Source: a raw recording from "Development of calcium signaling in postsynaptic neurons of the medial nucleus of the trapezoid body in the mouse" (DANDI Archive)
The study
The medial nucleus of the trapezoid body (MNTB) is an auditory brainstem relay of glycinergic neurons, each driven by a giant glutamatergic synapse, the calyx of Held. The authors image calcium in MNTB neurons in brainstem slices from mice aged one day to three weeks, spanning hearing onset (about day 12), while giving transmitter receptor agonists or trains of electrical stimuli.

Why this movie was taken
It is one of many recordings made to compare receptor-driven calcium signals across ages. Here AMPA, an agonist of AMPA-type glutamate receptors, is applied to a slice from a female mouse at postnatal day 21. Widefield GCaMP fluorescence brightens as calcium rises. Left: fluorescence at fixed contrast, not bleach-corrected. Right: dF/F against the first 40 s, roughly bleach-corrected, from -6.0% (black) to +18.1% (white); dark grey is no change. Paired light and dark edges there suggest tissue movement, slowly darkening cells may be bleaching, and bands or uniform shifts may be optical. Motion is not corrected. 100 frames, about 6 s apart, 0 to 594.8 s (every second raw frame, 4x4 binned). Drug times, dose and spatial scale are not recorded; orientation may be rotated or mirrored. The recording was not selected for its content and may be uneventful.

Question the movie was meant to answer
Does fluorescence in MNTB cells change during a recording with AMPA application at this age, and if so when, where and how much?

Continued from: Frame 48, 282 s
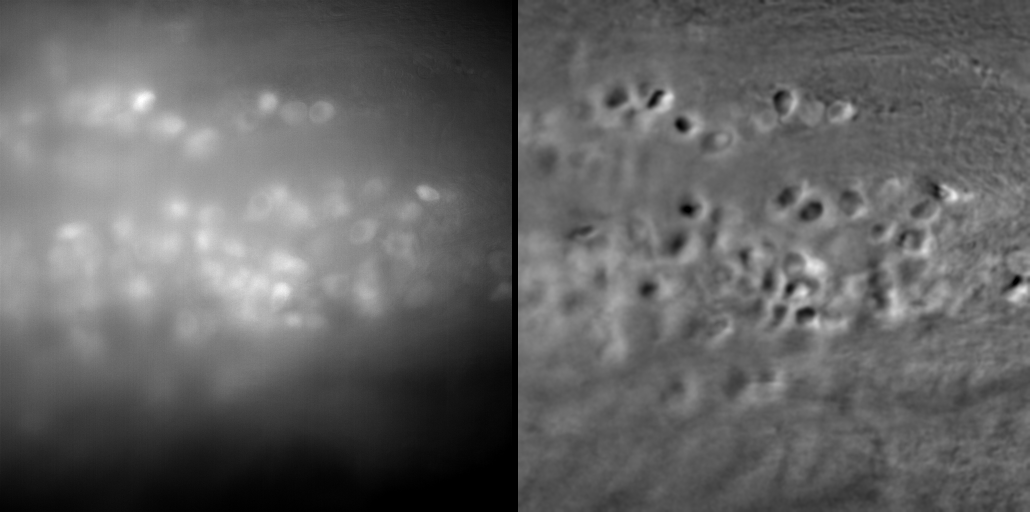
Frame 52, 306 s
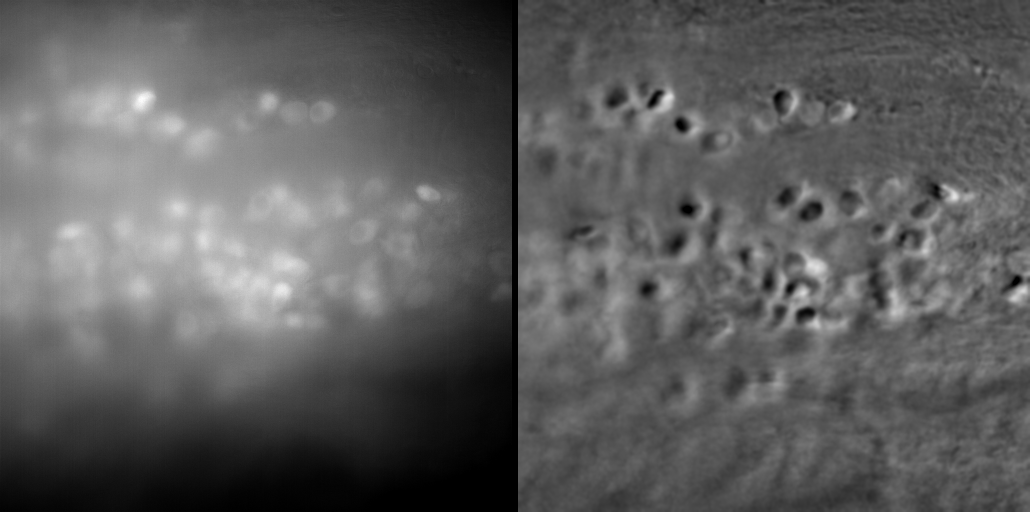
The MNTB neurons show no new calcium response over these 24 s, and their raised signal keeps sinking slowly. Pooled signal across the nucleus falls from about 4.8 to 3.7%, at both ends alike, more than 150 s after onset. The middle cell of the row of three and the faint soma beside it still stand slightly above their surroundings, while the dark soma and the paired rims are unchanged. A weak, waning AMPA drive balanced against extrusion would give such a tail; bleaching and further blurring of in-focus cells contribute an unknown share.

At 288 s both sparsely labelled flanks darken together and recover by 294 s, without individual somata changing contrast. This is the fifth such episode since the response began, after two longer ones before it, and the last three came about 30 to 36 s apart. That spacing hints at a repeating cause, such as cycling bath level or suction, rather than neuronal activity or separate drug applications, though sampling every 6 s leaves its true rhythm uncertain.

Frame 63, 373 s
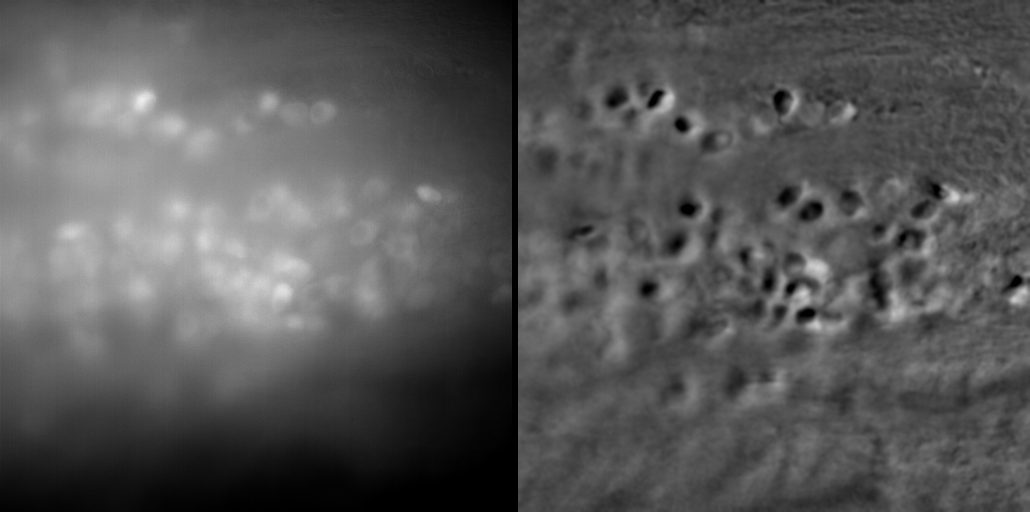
The MNTB neurons show no new calcium response over these 67 s, and no soma brightens throughout as the early responders did at 150 s. The tail of that response keeps shrinking: pooled signal across the nucleus goes from about 3.7 to 2.4%, with small rises and falls of under 1% on the way that the flanks share. If AMPA is still present, its drive is now weak; receptor desensitization and strong potassium currents could both hold mature neurons there, but so could washout.

The middle cell of the row of three now barely stands out from its surroundings. Slow calcium clearance would do this, and so would the steady loss of focus.

The slow fall crosses cells and the tissue between them alike. Pooled light from deeper neurons would behave this way, but so would imperfect bleach correction, and at this size the two cannot be separated. The paired rims and dark somata keep their shapes, so the slice remains displaced from baseline, and those dark cells cannot be read as having lowered calcium.

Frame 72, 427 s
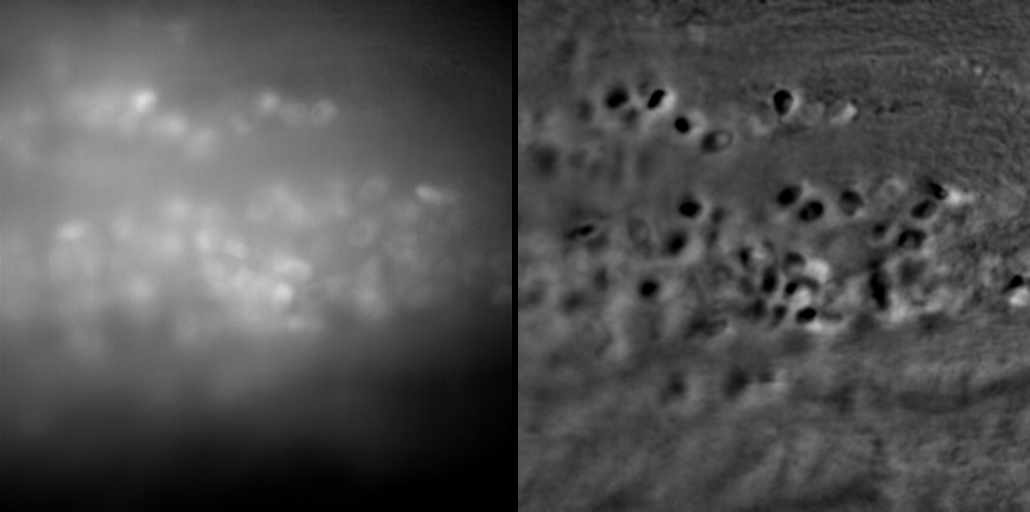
The MNTB neurons show no new calcium response over these 54 s, and the last trace of the early response has largely gone. Pooled signal across the nucleus reaches about 1% by 427 s, after a brief shared lift near 409 s. The middle cell of the row of three now merges with its surroundings, and its outer neighbour is reduced mainly to a light rim. Slow calcium clearance after AMPA washout or receptor desensitization would fit. Other responders, including the ring-like soma in the opposite border group and several in the dense cluster, also darken slightly, but so does the dark soma that never clearly responded. Bleaching of in-focus cells, which a tissue-wide correction would miss, or further focus drift is therefore at least as likely as calcium falling in the responders.

At 391 s both sparsely labelled flanks darken and recover by 397 s without individual somata changing contrast, another optical episode like the earlier ones. The paired rims keep their form, so the slice remains displaced and return to resting calcium cannot be confirmed.

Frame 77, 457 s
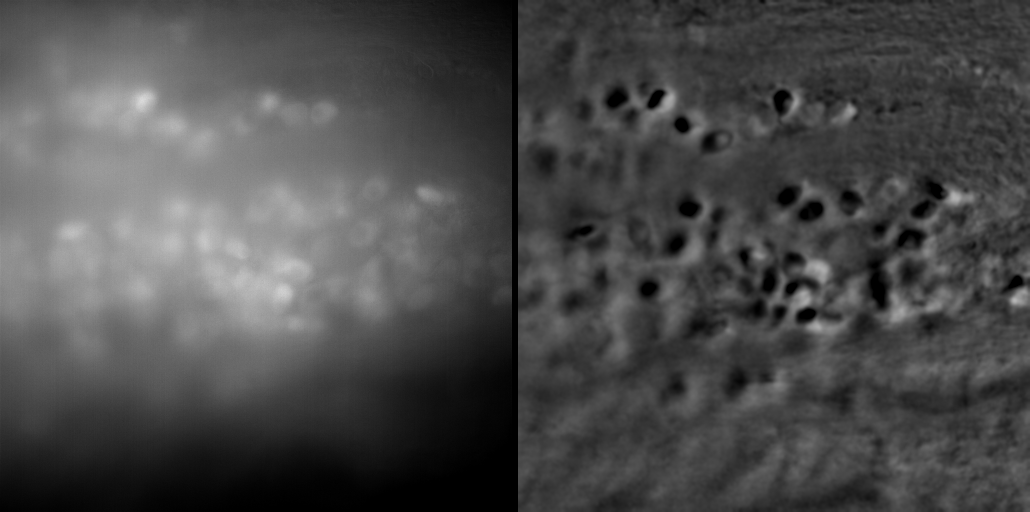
The MNTB neurons show no new calcium response over these 30 s, and the earlier one does not return. The middle cell of the row of three still merges with its surroundings and its outer neighbour keeps only a light rim, about five minutes after the onset at 150 s. These neurons are probably near rest, whether because AMPA has washed out or because desensitized receptors and potassium currents now hold calcium entry below detection.

The nucleus dims by about 1% to reach baseline at 457 s, somata and the tissue between them together, with little change in contrast between neighbours. The end of a slow calcium decline, residual bleaching or a small illumination shift could each do this. The dark somata and paired rims keep their forms, so the slice has settled away from its baseline position. Without a return to that position, full recovery of resting calcium still cannot be tested.

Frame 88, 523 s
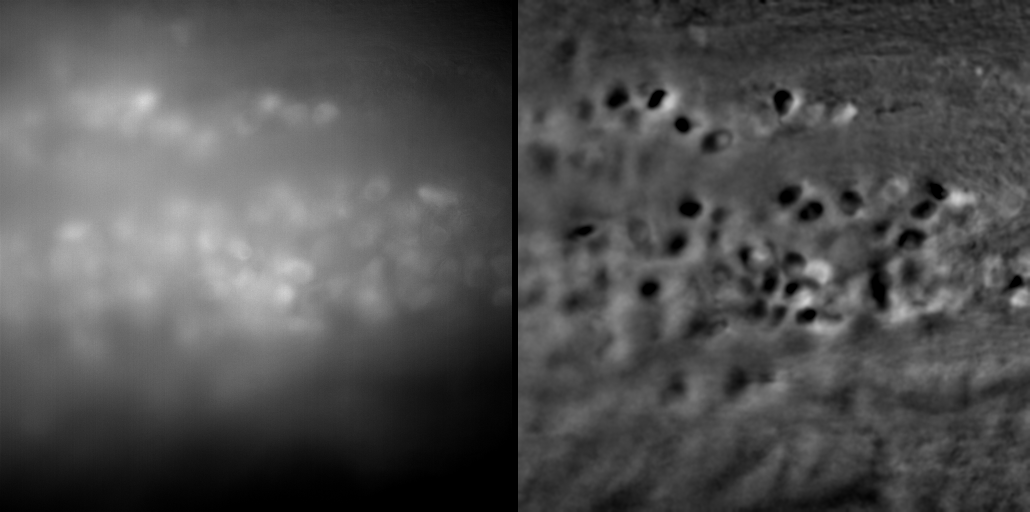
The MNTB neurons stay near rest through 523 s, with no convincing second calcium response. The whole nucleus brightens by about 2% between 469 and 523 s, a little over 1% of it in the last two steps, but somata and the tissue between them rise together. The rounded soma between the dark soma and the small bright cell, an early responder at 150 s, lightens only as much as its surroundings, and the bright cell in the dense cluster keeps the same contrast. The outer cell of the row of three and its middle neighbour gain about 1% or less on the tissue around them, but gradually, as expected if they are moving in focus rather than responding to renewed AMPA.

At 150 s, by contrast, many somata stepped above their surroundings within 6 s. A slow, shared lift of this size is more likely an optical or bath change, although weak calcium loading in out-of-focus neurons cannot be excluded. Both cell-poor flanks also darken at 486 s, at 504 s and again at 516 s, so the bath or illumination is disturbed more often now. The dark somata and their rims barely change.

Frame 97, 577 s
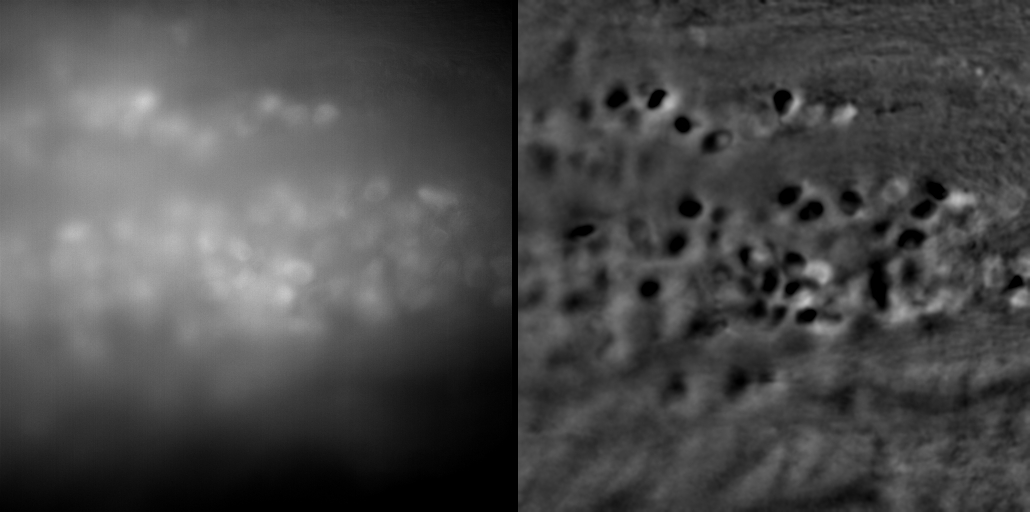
The MNTB neurons show no population calcium response between 523 and 577 s. The slight brightening of the nucleus at 523 s lingers to about 565 s and then vanishes, with signal back at baseline by 577 s. Somata and the tissue between them, cell-poor areas included, dim together over the last steps. No soma shows the shared step seen at 150 s: the bright cell in the dense cluster keeps its contrast, and the rounded soma near the small bright cell remains darker than its surroundings.

A weak calcium rise in out-of-focus neurons could come and go this way, but a shared optical shift does so more simply, and both flanks darken again at 528 to 534 s and at 547 s. The outer cell of the row of three gains slightly on its surroundings throughout, too slowly for a drug response and as expected of a cell drifting into focus. The signal at the sparse edge lies beside a dark rim, where displacement is as likely as raised calcium. Dark somata and paired rims keep their shapes, so the slice has not returned to its baseline position.

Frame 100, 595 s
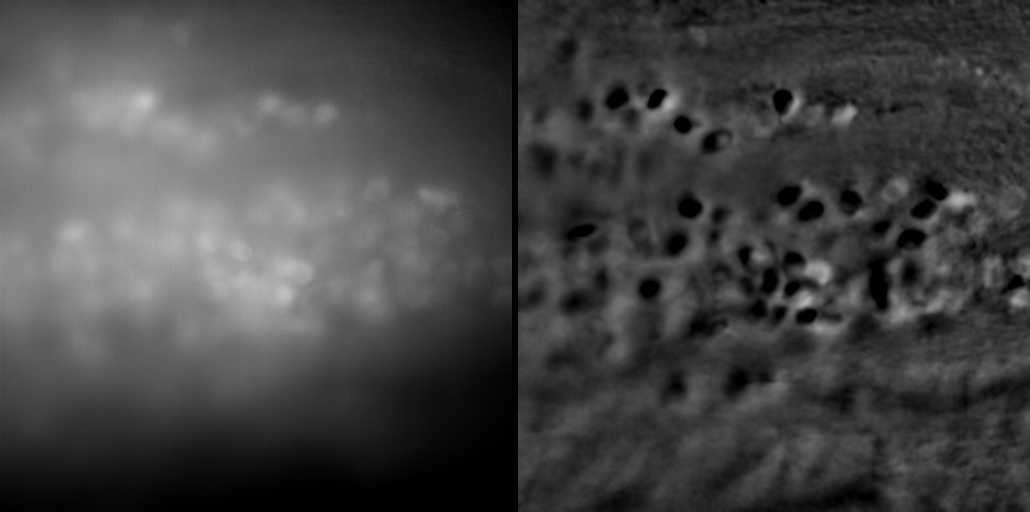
The MNTB neurons end the recording with no new calcium response: from 577 to 595 s no soma brightens throughout, and none clearly gains contrast against its neighbours. The bright cell in the dense cluster and the one at the far sparse edge keep their light signal beside dark rims, which fits lasting displacement better than calcium still being cleared. The nucleus and its cell-poor flanks dim slightly together, which suggests an optical or bleaching change rather than falling calcium.

Across the recording, the likely AMPA response is one broad calcium rise: somata near the sparse end step up at 150 s, the whole nucleus follows to about 10% between 174 and 204 s, last at the opposite end, and the signal then decays over several minutes. Strong potassium currents and calcium buffering in mature neurons may limit its size, but that is not tested here. Without drug timing its cause is inferred, and because the bleaching correction is anchored to these last seconds, the return to baseline is partly built in.

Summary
MNTB principal neurons are normally driven by the calyx of Held, whose glutamate opens AMPA receptors. Applied AMPA bypasses the calyx; calcium can then enter through the receptors themselves, which are calcium-permeable at this synapse (PMC6961283), and through voltage-gated channels, while buffering, extrusion and potassium currents limit it. The neurons rested without a cell-wide rise until 144 s, while the slice drifted from the first frames. At 150 s several somata toward the sparse end stepped up by about 4 to 8% within 6 s. By 156 s the rise had swept through most of the nucleus. It kept building, peaking at about 10 to 11% near the sparse end and centre at 174 to 180 s and at the opposite end at 204 s. It then decayed over minutes, to half its peak by about 280 s and near 1% by 427 s. A slight shared brightening around 523 s was not a somatic response. Cell-poor flanks dimmed briefly and repeatedly before, during and after the response, probably for optical reasons. By 595 s many originally sharp somata were blurred or had dark dF/F interiors, from focus loss, displacement and bleaching.

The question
The movie answers this largely yes. Fluorescence rises across the MNTB from 150 s, first and steepest near the sparse end, with half-rise at about 154 s there and 170 s at the far opposite end. Pooled signal reaches about 10 to 11%, and single in-focus somata about 11 to 18%. These values include scattered light from out-of-focus cells and processes; the somata's own excess over their surroundings is smaller, commonly 3 to 6%. Four other AMPA recordings in the dataset, at postnatal days 8, 14 and 21, show a tissue-wide rise beginning between about 140 and 200 s, whereas an NMDA recording from the same mouse shows none, only slow wobbles of 2 to 3%. That makes AMPA the likely cause here, and a purely optical one unlikely, though drug times are not stored. The late darkening does not show calcium falling below rest. Because the bleaching correction is anchored to the last 40 s, complete recovery cannot be claimed.

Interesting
First, the rise crossed the nucleus, with the far opposite end about 16 s late at half-rise and 24 to 30 s late at peak. I am confident of the order, but not of its cause: drug arrival from one side, greater depth of the opposite, blurrier cells, or regional receptors and buffering. Reversing the perfusion direction with a tracer dye, and registered focal stacks, would separate these.

Second, one soma among the responders brightened only as much as the haze around it, while its neighbours clearly rose. It could have few AMPA receptors, strong buffering or poor health, but it was already blurring, so confidence is low. Refocused imaging with a potassium challenge, then patch recording of AMPA currents, would test this.

Third, the tissue kept moving, and sharpness fell by about 40% by the end. The drift began before the response, so AMPA did not start it, although the sideways slide seemed to quicken between 150 and 174 s. Other slices, including the NMDA one, also drifted and blurred, which favours settling or perfusion over AMPA-driven swelling. Volume imaging with a calcium-insensitive marker, with and without AMPA and its blocker, would decide.

